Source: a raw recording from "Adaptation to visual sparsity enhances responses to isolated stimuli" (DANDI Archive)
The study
The authors image genetically targeted neurons in the optic lobe of living, head-fixed flies by two-photon microscopy while the fly views light and dark patterns. They ask whether and how ON (brightening) and OFF (darkening) pathway neurons change their responses with stimulus sparsity, that is, whether contrast changes are rare and isolated or dense. The optic lobe is built of repeating columns; neighbouring columns serve neighbouring points of the visual field.

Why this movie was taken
It is one of many recordings across cell types, not chosen for what it shows. Mi1 neurons (ON-pathway medulla cells; R19F01 driver) express GCaMP6f, brighter with more calcium, in a female aged 2-7 days. One optical plane. Top: fluorescence. Bottom: difference from each pixel's median in this clip (grey none, white brighter, black dimmer). About one minute, from 4.8 min into a 15 min recording; 168 frames, each averaging 3 raw frames, about 0.36 s apart (rate inferred, times approximate). Which stimuli were given, and when, is not recorded; scale and orientation are unknown. Background was subtracted and images smoothed. Speckle is photon noise; paired black and white edges may be tissue motion; faint stripes may be stray stimulus light. Bleaching was not corrected.

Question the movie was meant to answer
Does calcium in Mi1 neurons change during visual stimulation, and if so where, when and in what pattern across the plane?

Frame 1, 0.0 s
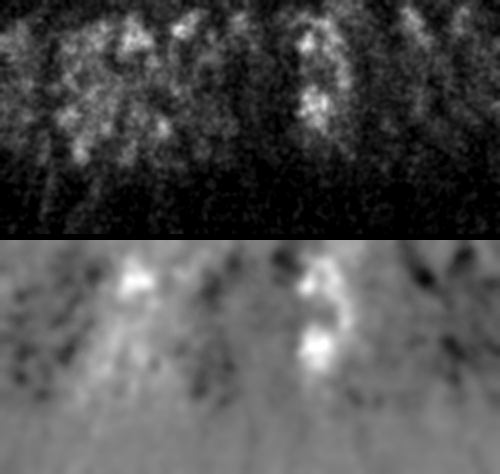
Mi1 is a columnar neuron of the medulla, with about one cell per column, so a row of Mi1 cells forms a map of visual space. From other work, photoreceptors drive L1, which hyperpolarizes to light and releases less glutamate. Glutamate acting through GluClα, together with GABA acting through Rdl, shapes Mi1's ON response [PMC6845231]; brightening relieves inhibition and Mi1 depolarizes. Mi1 has dendrites in layers M1 and M5 and an axon in M9/10 [PMC5991427], where its acetylcholine probably excites T4, the ON direction-selective cell [PMC5435463]. GCaMP6f follows the resulting calcium, though it lags and smooths the voltage. The experiment asks whether these ON responses depend on how sparse the contrast changes are.

Activity is already patchy. One column is strongly elevated: two swollen arbors, joined by a curved neurite, all stand above their median, so calcium is high across several compartments of what is probably one Mi1 cell. A second site is raised at a tuft, with a weaker, diffuse rise beside the fibres below it. Several other columns look low, but their usual arbors and fibres are poorly matched to the clip's median, so the tissue probably sits at a slightly different depth and inhibition cannot be claimed. Thin fibres leave the arbor band on one side. Mi1 sends nothing beyond M10 and medulla somata lie in the outer cortex, so these are probably cell-body fibres, making that side distal and the tufts at the opposite edge proximal.

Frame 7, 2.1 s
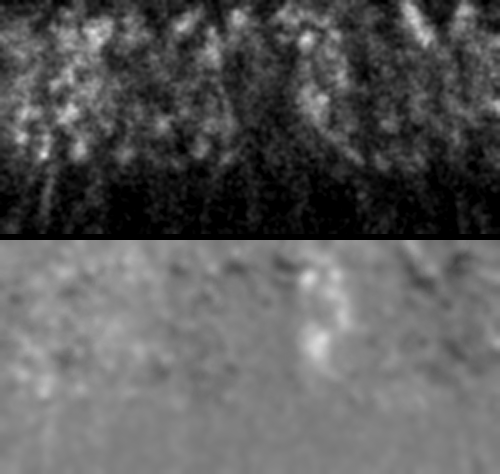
The apparent map of raised and lowered Mi1 columns collapses mainly because the tissue returns to its usual depth, while one column's calcium genuinely declines. Until 1.4 s the arbors and cell-body fibres match their usual layout poorly; between 1.4 and 1.8 s both snap back together, and most of the dim columns recover in that same step. Their earlier loss, which reached about 60% of median in the column beside the raised tuft near 0.7-1.1 s, therefore cannot be read as inhibition.

The strongly active column dips at 0.4 s, rises again by 0.7-1.1 s, then declines, but at 2.1 s both arbors and the neurite still stand clearly above median, the fibre-side arbor by about two thirds. Because this excess survives the return to the usual plane, it is a real calcium elevation in what is probably one Mi1 cell. The tuft's excess more than halves by about 1.1 s and keeps fading. Local brightening that has ended, with inhibition returning, would explain both declines; slow GCaMP decay could also contribute.

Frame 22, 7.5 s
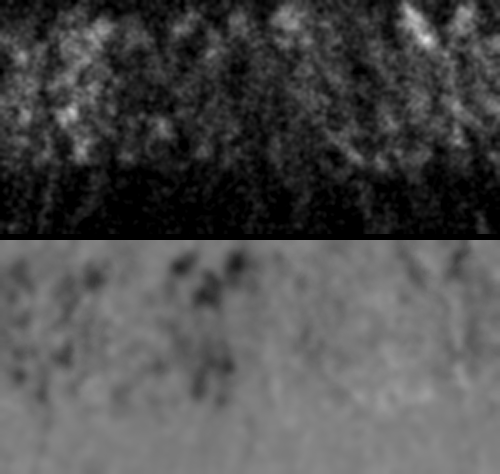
The strongly active Mi1 column returns to its usual calcium level, and the clearest activity is now suppression in the central columns. The active column's fibre-side arbor falls from about two thirds above median at 2.1 s to under a third by 2.8 s and about a tenth by 3.9 s, continuing a decline that began after 1.1 s. Loss of local drive followed by GCaMP decay would give such a fall.

All columns dim by about a quarter at 5.0-5.3 s and again at 7.5 s. The cell-body fibres dim by the same fraction, so this shared part is probably a focus or brightness change, although a full-field calcium response is not excluded. Against it, one central tuft stays nearly half below median at 5.7 s, when the rest has recovered, and remains low through 6.4 s. From 7.1 s its neighbouring tufts and the fibre-side arbors beneath them fall too, reaching about half of median at 7.5 s, while columns in the half beyond them hold up better. That extra, local loss probably reflects darkening at those visual points, with more inhibition of Mi1, though surround inhibition or withdrawn excitation could also explain it. No column shows a comparable new rise.

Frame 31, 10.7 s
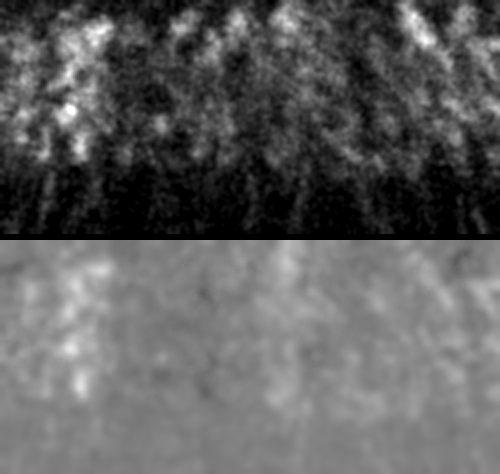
Mi1 calcium rises in two groups of columns while the central inhibition lifts. The columns at one end of the row dim with the rest of the plane at 7.5 and 8.2-8.5 s, so they are not specifically suppressed then. They stand above median by 9.2-9.6 s, by about 15-20%, fall back at 9.9 s, then reach their strongest excess at 10.7 s, about a third above median and twice the rise shared across the plane. Patches from the tuft to the fibre side rise together, as expected if depolarization spreads through one or a few Mi1 cells. Local brightening that relieves inhibition probably drives this.

The central tufts and the arbors beneath them stay suppressed through 8.5 s, one tuft more than half below its median at 8.2 s. Two tufts recover by 9.2 s while the patch between them lags. A column just beyond the central tufts gains calcium along much of its depth from 8.5 s, peaking near 9.2 s and again at 10.7 s at nearly half above median, and a tuft in the opposite half is briefly raised at 7.8 and 8.9 s. These differences suggest separate local inputs. The pulse at 10.7 s is partly shared with the cell-body fibres, so focus probably inflates it.

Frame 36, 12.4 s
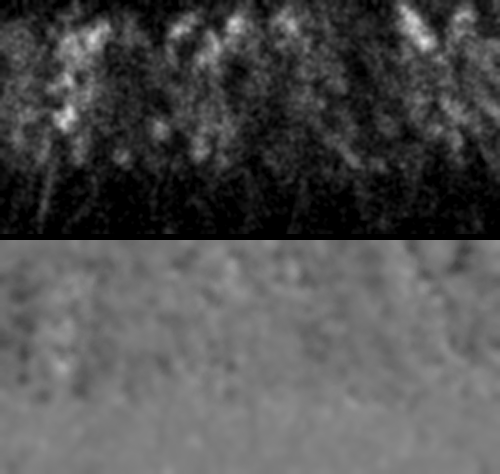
The burst of Mi1 activity at the end of the row ends within two frames. At 11.0 s those columns are still raised at several depths, though most of the excess is now shared by the plane, and a central tuft and the column beyond it are raised too. By 11.4 s everything drops below median together. The cell-body fibres dim by about a fifth in the same step, so the undershoot of the burst columns is largely a focus or brightness change and is not evidence of active inhibition; loss of drive with GCaMP decay is enough to explain the end of the burst.

One column does lose calcium of its own. The outermost column at that end falls to about 30% below median at 11.4 s and stays 20-30% low along much of its depth through 12.4 s, while its neighbour recovers at 12.1-12.4 s, mainly at its middle and fibre-side arbors. Darkening or surround inhibition at one visual point could produce this contrast, although paired bright and dark patches suggest a small tissue shift exaggerates it. Most other columns stay near their median once the shared dimming is allowed for, with no new strong response.

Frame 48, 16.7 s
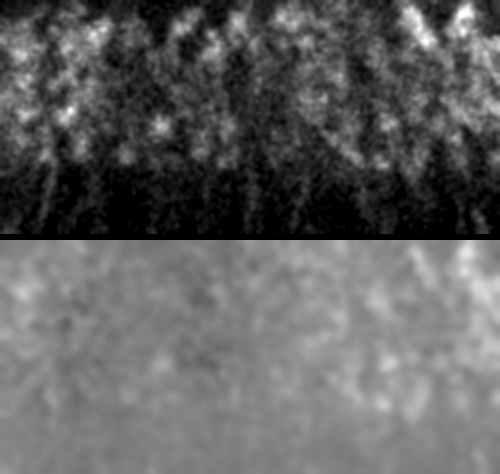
Mi1 excitation has moved to the opposite end of the row from the 10.7 s burst and appears in two pulses. At 13.1-13.8 s most columns sit near median, apart from a weak trough along one column at the earlier-active end. By 14.2-14.6 s calcium rises across many columns of the opposite half, most strongly in the outermost tuft, which gains about 40%, then falls back by 15.3 s. It stays near median at 16.0 s and returns at 16.7 s, now in tufts, middle patches and fibre-side arbors together. The outermost column at the earlier-active end also rises from 16.3 s.

Central tufts are instead low by 14.6 s, one by about a third, and stay low while the opposite half is raised. That opposition, and its return at 16.7 s as the column beside the outermost one falls behind the rest, favours local brightening and darkening over a uniform flash. The spread of dimming at 15.3 s is different: all columns and the cell-body fibres dim together by about a fifth to a third, so a focus or brightness change probably accounts for it. The broad part of each rise could reflect neighbouring Mi1 cells responding together, but a similar shared change may add to it.

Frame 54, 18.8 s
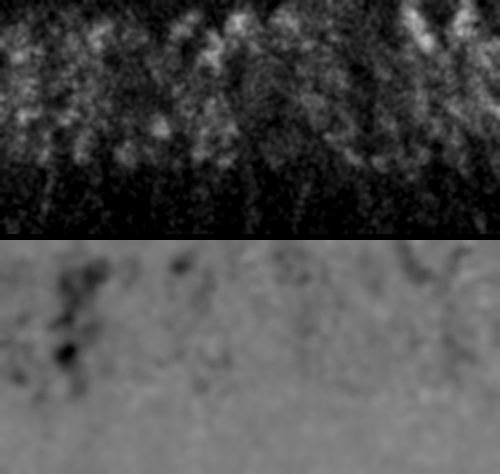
Neighbouring Mi1 columns at the end that was active at 10.7 s now carry opposite signals, and suppression wins by the end of the interval. The outermost column stays above median at several depths from 16.7 to 18.1 s, fades at 18.5 s and is below median by 18.8 s. The column beside it weakens from 17.8 s and then drops steeply at 18.8 s from tuft to fibre-side arbor, to about half its median, so the loss probably reaches the whole Mi1 cell. Darkening at its visual point, with more inhibition, would explain this, as would surround inhibition while its neighbour is excited: relative to the rest of the plane the column already lags from 16.7 s, during its neighbour's excess. The continued fall after that neighbour fades makes the surround alone less likely.

A more central tuft and a fibre-side patch brighten by 17.4 s; the tuft falls below median by 18.8 s, while the patch returns near it. The opposite half loses its excess gradually. Dimming by about a quarter across the plane and in the cell-body fibres at 18.8 s suggests a focus shift or shared darkening, but it is only about half of this one column's loss.

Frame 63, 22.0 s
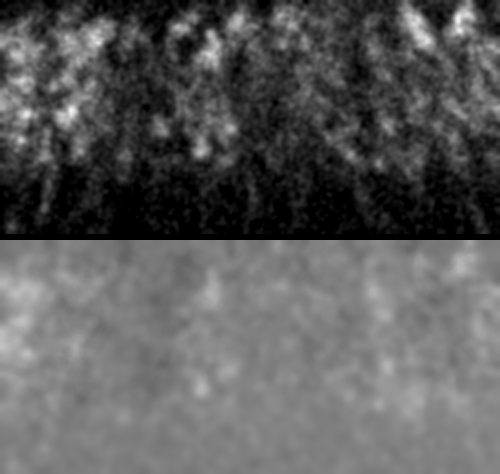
One Mi1 column stays suppressed for about two seconds beyond the shared dimming, then recovers in steps. From 19.2 to 19.9 s its tuft, middle patches and fibre-side arbor are about 40% below the rest of the plane, although the dimming elsewhere lifts by 19.2 s. That separates a lasting, column-specific loss from the shared dip and strengthens the case for sustained local inhibition, probably while its visual point stays dark.

The deficit shrinks at 20.2 s and is nearly gone at 20.6 s. The same compartments drop again by 20.9-21.7 s; part of that dip is shared by all columns and the cell-body fibres, but at 21.3 s the column is still about a quarter below the rest. By 22.0 s it is near or slightly above median, and the outermost neighbour is clearly elevated at several depths, consistent with local brightening or rebound.

The patch between the central tufts is raised from 19.2 s and surges at 20.2 s to about half above its median, with the fibre-side patches beneath it, then weakens and rises again at 22.0 s. The surge exceeds any plane-wide change, so local drive is likely there. Shared visual drive, focus shifts or stray light may contribute to the common rhythm.

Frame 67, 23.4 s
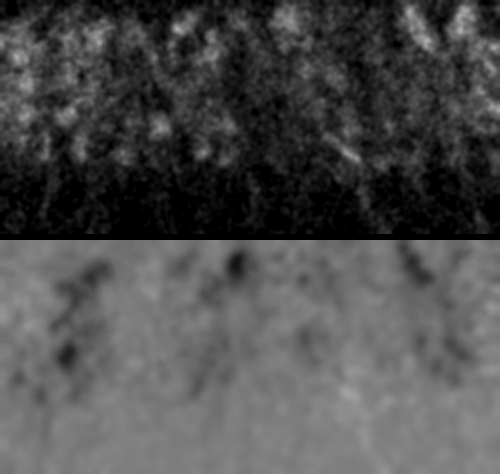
Mi1 excitation at the earlier-active end gives way to dimming across the row, in which only one central column clearly loses calcium of its own. The outermost column peaks at 22.4 s in a stack of patches from tuft to fibre-side arbor, about two thirds above median while the rest of the plane rises only a tenth, then declines to near or slightly below median by 23.4 s, a brief response consistent with local brightening. A tuft farther along the row rises only at 22.7 s, by more than half, so excitation is not synchronous.

A central tuft sinks progressively from 22.7 s and is more than half below median at 23.4 s, well beyond the shared change, so darkening at its visual point, with more inhibition of Mi1, is likely there; lateral inhibition could contribute. The outermost cell's neighbour and a tuft toward the opposite end also drop steeply at 23.4 s, but the whole plane dims by nearly 30% in that step and the cell-body fibres by about a fifth, which accounts for most of their loss. Dark-looking columns are those with bright resting arbors; the gaps between them have little fluorescence to lose, so their grey does not argue against a focus or brightness change.

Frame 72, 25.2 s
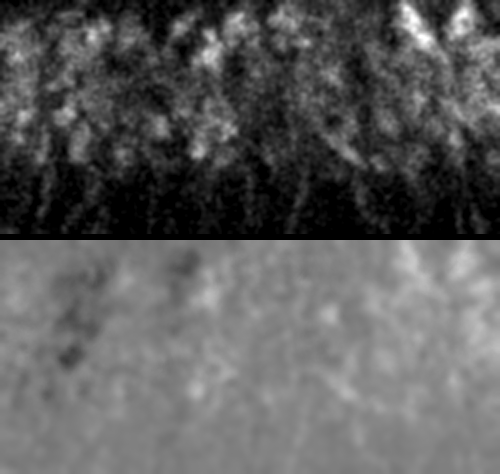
Mi1 columns in the half opposite the 10.7 s burst become excited, while one column near the other end stays low. At 23.8 s the whole plane is nearly 40% below median and the cell-body fibres dim equally, so this trough is probably mostly a focus or brightness change. By 24.1 s, with the fibres back at baseline, the outermost tuft and several fibre-side arbors in the opposite half have risen, the arbors by about two thirds. The tuft beside the outermost one recovers most of its loss in the same step, passes its median by 24.9 s and is more than a quarter above it at 25.2 s; patches farther along that column follow the same course. Local brightening that relieves inhibition probably drives this.

The low column stays about 40-45% below median through 24.9 s, 20-30% below the rest of the plane, from tuft to fibre-side arbor. It only partly recovers at 25.2 s as the whole plane rises, consistent with its visual point remaining dark. Centrally, one tuft is recovering by 24.9 s while its neighbour lags. Between them, a tuft-level patch and a fibre-side patch brighten at 25.2 s, but sharper fibres then suggest focus adds to that last rise.

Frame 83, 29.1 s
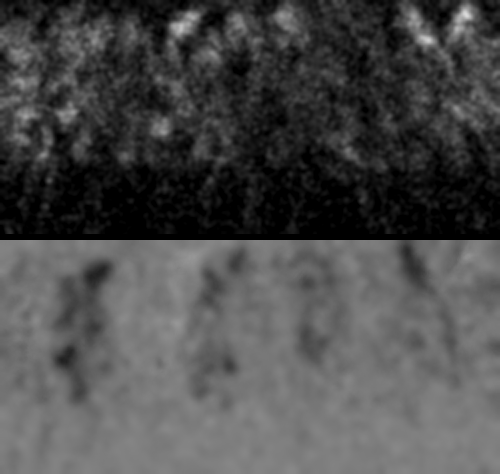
The main new event is a brief, strong calcium rise in one central Mi1 column. Its tuft is raised by about 40% at 28.4 s and 80% at 28.8 s, with the patches beneath it, and has lost nearly all of that excess by 29.1 s. The rest of the plane is dimming at 28.8 s, so this is local drive, probably brightening at a single visual point.

Elsewhere, fibre-side arbors in the half opposite the 10.7 s burst are raised at 25.9-26.6 s and fade by 27.3-27.7 s, while the outermost column stays raised, mainly at its tuft, through 28.8 s. The column low since 23.4 s remains low from tuft to fibre-side arbor, 20-30% below the rest of the plane for most of the interval and about 10% below it by the end. Several seconds of suppression suggest persistent or repeated darkening at its visual point. Two central columns dip around 26.3 s and partly recover.

By 29.1 s several bright columns look dark together, including the curved-neurite column, but the whole plane and the cell-body fibres dim by about a third in that frame. Most of the drop is therefore probably a focus or brightness change, not simultaneous inhibition of separate columns.

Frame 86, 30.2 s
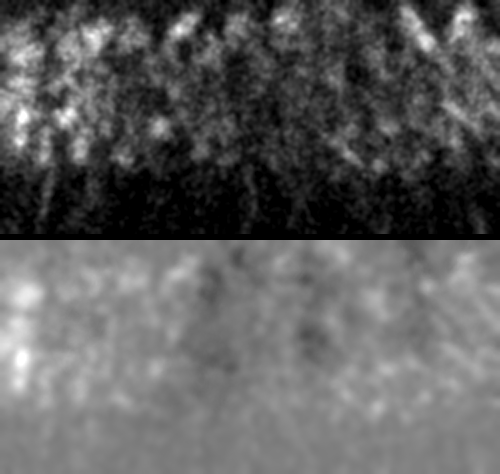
Mi1 excitation returns to the end that was active at 10.7 s while central columns stay low. The outermost column rises slightly by 29.5-29.8 s, then surges at 30.2 s in its tuft, middle patches and fibre-side arbor to about two thirds above median, consistent with depolarization spreading through one Mi1 cell. Its neighbour, low since 23.4 s, is catching up with the rest of the plane: its specific deficit is almost gone by 29.8 s, and it passes its median at 30.2 s together with everything else. Local brightening that relieves inhibition probably drives the outermost surge; for the neighbour, the end of darkening would suffice.

The central columns show the opposite sign. At 30.2 s a patch between the central tufts, the second tuft and a middle arbor beyond it remain roughly 20-30% below median while the plane as a whole is about 20% above it, so darkening or lateral inhibition probably still holds them down. The curved-neurite column recovers most of its loss only in the last step. The cell-body fibres also brighten by about a fifth then, so the widespread gain is partly focus or brightness; neither explains the outermost column's much larger rise or the central deficit.

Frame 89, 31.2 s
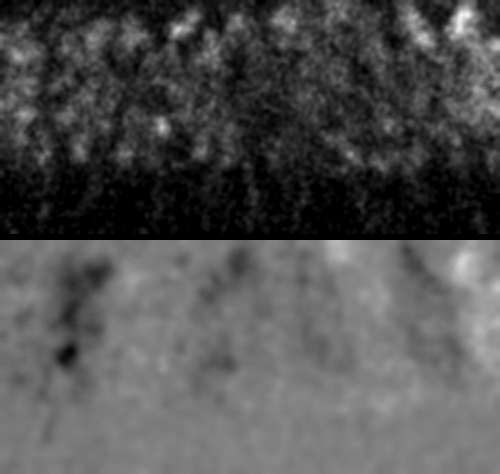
Mi1 excitation at the end active at 10.7 s collapses, and the column beside it swings back into deep suppression. The outermost column, at its peak at 30.2 s, weakens by 30.5 s and is below median by 31.2 s. Its neighbour, just released from inhibition, is near median at 30.5 s, loses calcium at tuft, middle and fibre-side arbor by 30.9 s, and is down to about half its median by 31.2 s, roughly 30% below the rest of the plane. Its brief recovery therefore looks like an interruption of a largely suppressed period, probably ended by renewed darkening and inhibition. Here the outermost column's excitation comes first, so delayed lateral inhibition or a pattern moving across both points remains possible.

At the opposite end, the outermost tuft and patches below it stand about a third above median at 31.2 s even as the plane and cell-body fibres dim by a fifth to a third. Local brightening is likely there. The drop of the curved-neurite column beside them matches the shared dimming and needs no separate inhibition. The central columns remain partly suppressed at 30.5 s and differ less from the plane by 31.2 s.

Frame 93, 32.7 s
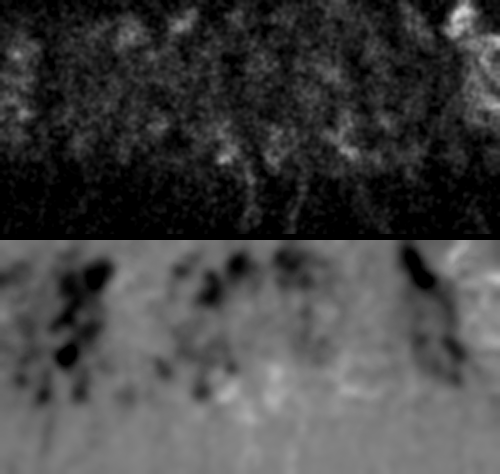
Most of the deepening in this interval is the tissue leaving its usual plane, not a wave of Mi1 inhibition. From 31.6 s the familiar arbors fade across nearly the whole row, some cell-body fibres disappear while others sharpen, and new curved arbors appear at the outer edge next to the curved-neurite column. By 32.7 s the columns with bright resting arbors have lost half or more of their fluorescence, and the arrangement of arbors matches the usual one poorly. A shift in depth explains all of these together; inhibition would dim the arbors without exchanging one set of fibres for another.

The shift leaves little that can be read as calcium. The long-low column is about 70% below median, but only 20-30% below the rest of the plane, similar to its deficit at 31.2 s, so its suppression may simply continue. The outermost arbors at the curved-neurite end are bright at 31.6-32.0 s, already raised before the shift, then return near median by 32.7 s. This could be a real response that ends, or different arbors passing through the plane. The tuft beside the long-low column brightens only at 31.6 s.

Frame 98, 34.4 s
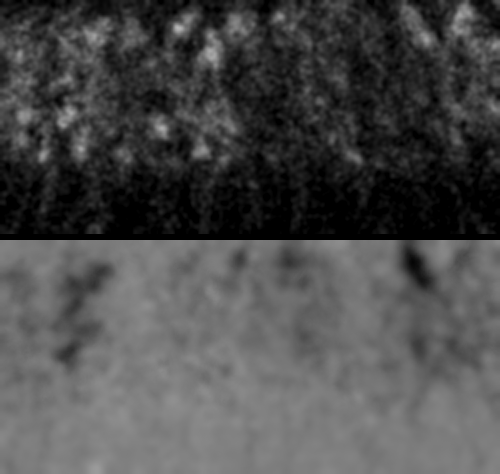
The tissue returns to its usual plane in a single step, and two Mi1 columns are then seen to be still suppressed. Through 33.4 s the familiar arbors remain missing and unusual cell-body fibres stay sharp. At 33.7 s the usual arbors and fibres reappear together within about 0.4 s, and most central tufts and small fibre-side arbors regain much of their brightness. Because the anatomy comes back with the signal, this recovery is mostly refocusing and should not be read as release from inhibition at many visual points.

Once the plane is restored, the long-low column is still about half below median at 33.7-34.1 s and a third below at 34.4 s. Relative to the rest of the row its deficit shrinks from about 25% to 10%, so its calcium is probably recovering. The curved-neurite column's tuft stays about half below median, some 20% below the rest, while columns beside it differ less. Prolonged darkening at those visual points, with more inhibition of Mi1, is a reasonable guess for both. The whole plane remains 20-30% low, as do the cell-body fibres by 34.1-34.4 s, so part of the loss is still shared and not column-specific.

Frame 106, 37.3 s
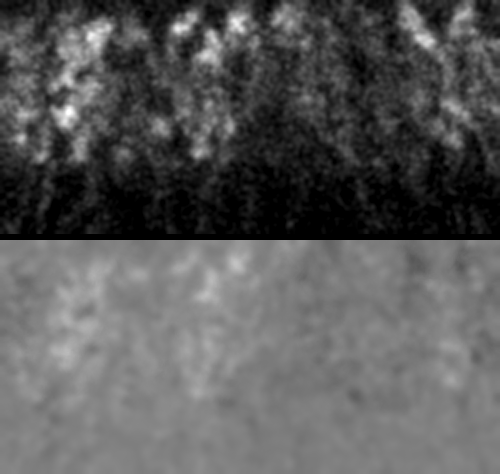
The long-inhibited Mi1 column near the end active at 10.7 s is released and then moves into excitation, while the opposite half becomes suppressed. The released column stays low from tuft to fibre-side arbor through 34.8 s, reaches its median by 35.5 s, then gains more calcium. Its excess is greatest at 36.6 s, when the middle-depth bright arbor is almost 40% and the tuft about a quarter above median; that arbor still leads at 36.9 s, and the excess is more even at 37.3 s. Fast recovery followed by a sustained rise suggests that inhibition was withdrawn as its visual point brightened, although rebound after long inhibition could contribute.

The opposite half follows a different schedule. The curved-neurite column's tuft eases by 35.5 s but remains low, as does the outermost tuft, which has been low throughout. From 35.5 to 36.9 s a middle arbor beyond the centre and fibre-side arbors in that half fall 25-40% below the rest of the plane. By 37.3 s these deficits have eased only partly, while central tufts and patches below them brighten. Opposite courses at the two ends suggest separate local inputs, with darkening likely across the opposite half.

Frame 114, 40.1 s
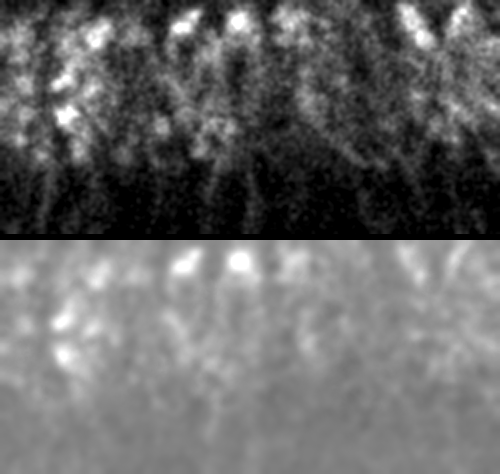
Mi1 excitation returns in two pulses and ends as a strong, multi-column response. At 37.6 s the newly released column near the end active at 10.7 s is still raised, mainly at its middle-depth arbor. By 38.0-38.3 s it has lost most of that excess, while its outermost neighbour, the first central tuft and the curved-neurite column's tuft are below median and stay low at 38.7 s; part of that dip is shared across the plane and the cell-body fibres.

The released column rises along much of its depth at 39.1 s, as does the second central tuft, which climbs further to about three quarters above median at 39.4 s. Both weaken by 39.8 s, though that tuft stays strongly raised. At 40.1 s the first central tuft jumps to join it, the released column's middle arbors rise by more than half, and the curved-neurite tuft becomes positive. Brightening at several visual points, relieving inhibition of Mi1, probably drives this.

A patch between the central tufts, bright at 37.3 s, does not share their surge, so the gain is not uniform. However, the cell-body fibres brighten at both 39.1 and 40.1 s, by a tenth to a quarter, so focus or brightness changes inflate both pulses.

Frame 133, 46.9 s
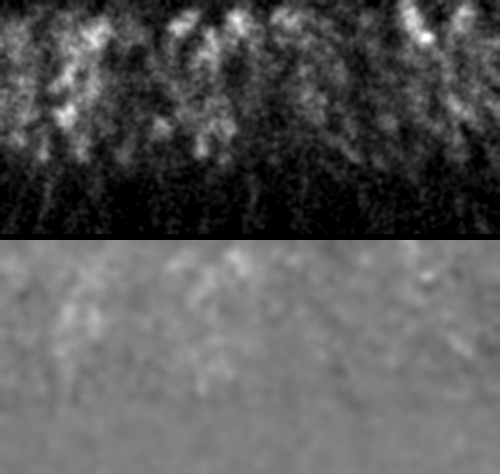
Mi1 excitation outlasts the 40.1 s surge by more than six seconds, then fades almost everywhere without giving way to strong suppression. The second central tuft stays far above its median from 40.5 through 46.5 s, mostly by 40-80%, and is still raised at 46.9 s. GCaMP6f decays much faster than this, so sustained or repeated brightening probably keeps Mi1 disinhibited at that visual point. The first central tuft instead comes and goes: strong at 42.2 s, weak by 43.3 s, strong again at 44.4 s and back near median at 45.8 s. These neighbours therefore probably receive different input.

The column released earlier also stays active through 45.8 s. Its middle-depth patches remain raised, and a parallel strand nearer the centre joins them more strongly, about 70% above median at 44.4-44.7 s. That strand may be a second Mi1 cell, although tissue movement could contribute.

At 46.5 s nearly all columns, including both central tufts, brighten together by about 40%, and by 46.9 s most of that is gone. The cell-body fibres share a quarter of brightening and then dim, so this one-frame pulse is probably largely a focus or brightness change on top of continuing central activity. The curved-neurite column ends near median.

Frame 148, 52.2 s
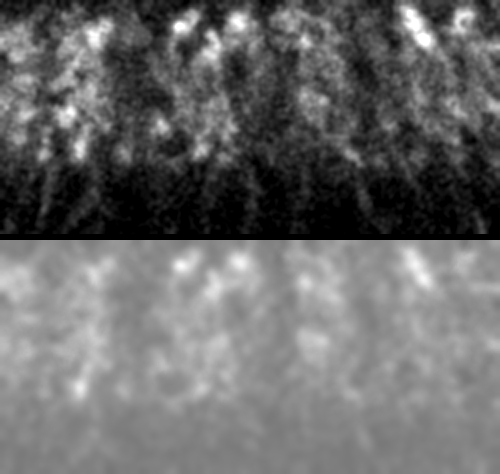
Mi1 excitation rebuilds from the centre of the row and spreads to a middle arbor beyond it. At 47.6 s the outermost columns at both ends dip, while the column near the end active at 10.7 s keeps a middle-depth excess. Both central tufts rise together at 48.3 s, weaken by 49.0 s, and rise again from 49.3 s; the first peaks at 50.1 s, about 80% above median, and the second is about two thirds above median from 49.7 to 50.8 s. A fibre-side patch between the first tuft and the released column peaks with the first tuft at 50.1 s. The middle arbor beyond the second tuft peaks slightly later, at 50.1-50.8 s. Local brightening that relieves inhibition probably drives these, with somewhat different timing in neighbouring columns.

At 51.1 s most columns fall toward median, but the second tuft and the arbor beyond it stay raised, arguing for persistent drive there. At 52.2 s nearly every column brightens by about 40%, including the earlier-active end and the curved-neurite tuft. The cell-body fibres brighten by a third in the same frame, so a focus or brightness change probably supplies much of this last, broad gain, although the central-to-opposite arbor still exceeds it.

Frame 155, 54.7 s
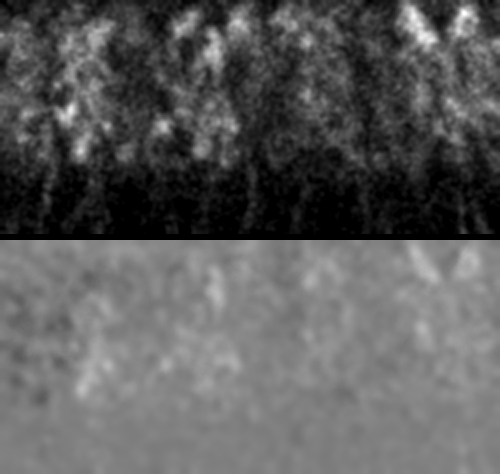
The broad Mi1 brightening breaks up, returns once, and leaves columns that lose calcium at different times. Some columns drop by 52.5 s, but the middle arbor beyond the second central tuft stays strongly raised, about three quarters above median, then declines by 53.2 s. At 53.6 s nearly all columns brighten again by about 40%. The cell-body fibres brighten by a third, so this second broad pulse, like the one at 52.2 s, is probably largely a focus or brightness change.

Within it, excitation favours the column between the central tufts: its tuft-level patch is highest at 53.6 s, almost two thirds above median, with the arbors below, stays strong at 54.3 s while the plane falls back, and weakens by 54.7 s. Neighbouring Mi1 cells therefore probably received brightening at different times, rather than one shared flash.

Near the end active at 10.7 s, one column keeps an excess mainly at its fibre-side arbor, while the outermost column falls about a tenth below median at several depths by 54.7 s and some 20% below the rest of the plane. Renewed darkening could explain that loss, though it is weak and mottled, so motion remains possible. The curved-neurite tuft and its outermost neighbour stay moderately raised.

